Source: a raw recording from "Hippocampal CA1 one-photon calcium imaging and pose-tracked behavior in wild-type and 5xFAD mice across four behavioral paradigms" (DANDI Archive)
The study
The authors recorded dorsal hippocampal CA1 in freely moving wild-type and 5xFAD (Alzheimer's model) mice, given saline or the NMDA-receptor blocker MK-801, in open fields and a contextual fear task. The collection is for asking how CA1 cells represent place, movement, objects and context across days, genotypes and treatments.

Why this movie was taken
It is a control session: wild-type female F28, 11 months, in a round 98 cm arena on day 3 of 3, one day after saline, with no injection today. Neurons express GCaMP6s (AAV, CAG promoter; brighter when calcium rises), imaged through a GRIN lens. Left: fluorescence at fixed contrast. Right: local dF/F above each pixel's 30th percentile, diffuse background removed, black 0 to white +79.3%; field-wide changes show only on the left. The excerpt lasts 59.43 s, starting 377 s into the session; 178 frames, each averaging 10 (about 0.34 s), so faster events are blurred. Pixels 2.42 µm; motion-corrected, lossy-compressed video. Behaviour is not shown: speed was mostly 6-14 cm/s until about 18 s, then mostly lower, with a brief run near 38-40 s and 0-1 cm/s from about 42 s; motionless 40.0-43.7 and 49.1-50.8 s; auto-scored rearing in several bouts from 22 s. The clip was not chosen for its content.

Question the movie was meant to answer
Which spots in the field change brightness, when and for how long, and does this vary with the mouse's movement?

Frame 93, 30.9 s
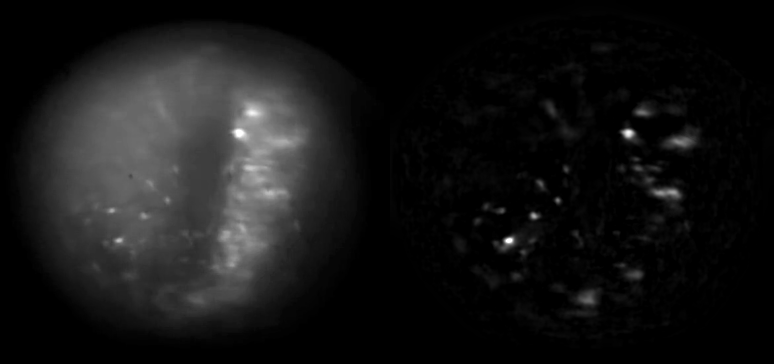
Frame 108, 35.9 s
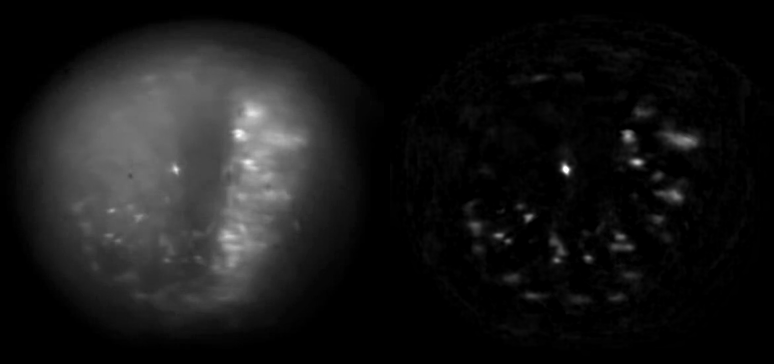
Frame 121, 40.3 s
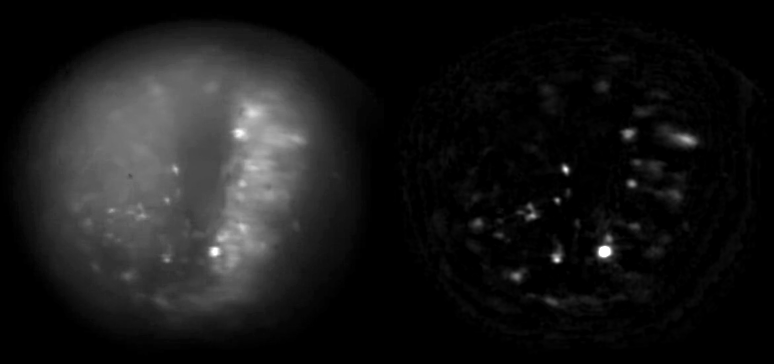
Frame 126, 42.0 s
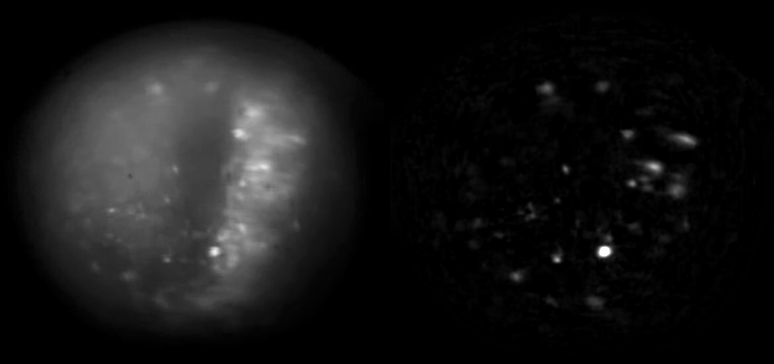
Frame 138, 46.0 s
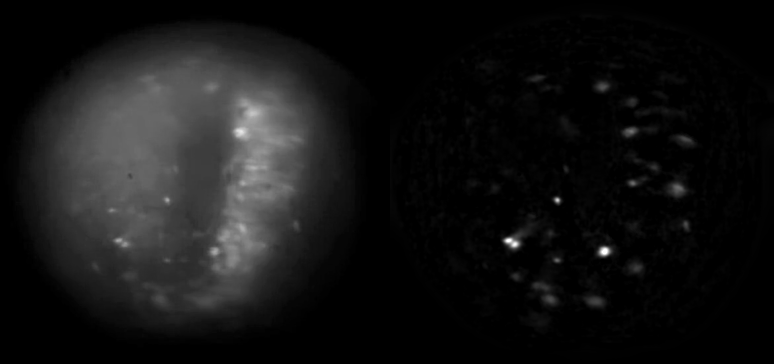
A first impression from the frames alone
A process-like streak brightens before its apparent soma and fades first. Seen: at 35.6 s little is present. At 35.9 s the streak is already clear while the round spot at its base is weak. By 36.6-37.3 s the spot saturates. By 40-42 s the streak has mostly faded while the spot persists. Known: a back-propagating burst should raise somatic calcium with or before dendritic calcium, whereas a local dendritic spike or plateau can precede strong somatic firing. Inference: this may be a dendrite-first event just before the run. A separate overlapping cell or a small focus shift could look the same, and display clipping hides the true peak of the spot.

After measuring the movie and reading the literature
Streak's early top is a separately active spot
A streak that seemed to light up before the nerve cell at its base is a mixture: its top is a spot that also flashed once, half a minute earlier, without the cell, while the part touching the cell starts at the same time as the cell within the movie's time resolution and then fades sooner.

The test that would decide this could not be run: lag between streak and cell over many events at full frame rate. The clip has one event of one cell, each frame averages ten, and the cell was not matched in the other movie of this mouse.

The event is real: tens of grey levels above noise of about one, image shift at most 0.15 px. The apparent lead splits in two. In frame 107 only a round patch at the streak's top is brighter. One frame later the cell and the streak touching it appear together, by about 20-25 units each. The cell is not weak then; it has a higher peak still to reach.

After separating overlapping templates in 72 variants, the patch leads the cell by 1.47-1.83 frames (about half a second) and the attached streak by 0.09-0.27 frame. Synthetic sources with the same onset, averaged tenfold, yield up to 0.61 frame for the patch and about 0.01-0.44 for the streak. So averaging plus kinetics can produce the streak's lead but not the patch's. Projection of depth onto one plane can produce the patch's apparent continuity with the streak.

The patch fired without the cell in one of its two detected events: at frame 10, with a matching footprint (r = 0.86) and no rise in streak and almost none in the cell. The reader named independent event times as refuting. For the leading part, one such event is seen.

Measurements against a plain overlap reading: the patch's other event falls within two frames of the cell's only major onset (about 6% by a crude chance estimate); the patch rebounds with the bump at 116; the third template takes negative weights earlier. The start of rearing at frame 107 could recruit both, but that is untested, as is a pure focus shift.

The streak does fade sooner: half-decay 3.4 against 4.7 s. A thin process clears calcium faster than a larger soma (PMC6664352), stimulated cultured hippocampal neurons rise first in dendrites (PMC9795003), and one-photon striatal neuropil leads and decays faster than somata (PMC6338468). A small fractional lead therefore does not imply a dendritic spike.

Across four movies neighbouring pixels led a bright event in 84 of 254 events and lagged in 73, so either order is common, though whether neighbours were other cells was not checked.

Seen: a composite streak whose early part is separately active. Untested: whose process it is. I put about 65% on another cell overlapping, 8% on a dendrite-first event. No source paper was found.

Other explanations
1) Dendrite-first event in the same cell, about 8%. For: the patch joins the streak and leads by about 0.5 s once; near-coincidence about 6% by chance. Against: patch fired alone at f10 with neither streak nor soma; round footprint; attached streak has no resolvable lead; a triggering dendritic spike should lead by milliseconds (established knowledge), though slower local build-up cannot be excluded.
2) The whole streak belongs to another cell, about 15%. For: faster decay; at f116 soma +10.3 against low +1.6. Against: common onset frame with the soma. Chance co-recruitment at rearing onset (scored from 35.6 s = f107) could give that.
3) Focus or motion change at rearing onset, about 5%. For: ring background +5 at f108-109; many pixels rise at f108-110 (247-256 against median 57). Against: shift ≤0.15 px, sharp local footprints, an event at f10. A pure depth shift was not tested.
4) Display clipping or dF/F damping: contributes to the impression that the spot is weak; does not make the upper lead, which is in unsaturated left-panel values.

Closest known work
Nearest: PMC6338468 (opened at passages), one-photon GCaMP6s in freely moving mice, striatal cholinergic neurons: surrounding neuropil rises before somatic events and decays faster (2.32 vs 4.35 s). Same: signal around a soma leads and fades first. Differs: diffuse neuropil, striatum, rise from 2 s before, population average.
PMC9795003 (opened at passages): cultured hippocampal neurons; stimulated calcium rises first in dendrites, later in centre and nucleus, with lags at 25-75% of maximum. Differs: in vitro, Fura-2.
PMC6664352 (opened at passages): review; slower decay at the larger soma.
PMC13475495 (opened at passages): CA3 two-photon in vivo; dendrites mostly synchronous with soma, some putative dendritically initiated spikes. Differs: resolved dendrites.
PMC5871355 (opened at passages): CNMF-E; high spatial overlap is intrinsic to microendoscopic data.
PMC10153397: abstract only.
Left as new: nothing established; one ambiguous CA1 example.

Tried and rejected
NMF with 2-4 parts: only k=4 isolated the upper patch, and other parts mixed background. First neighbour-lag script crashed, rerun. First onset fit crashed on two of three traces, replaced by grid search. Matching the cell by eye in rec_16239796 failed. The bright cell at (214,253) lighting at f118 is a different cell.

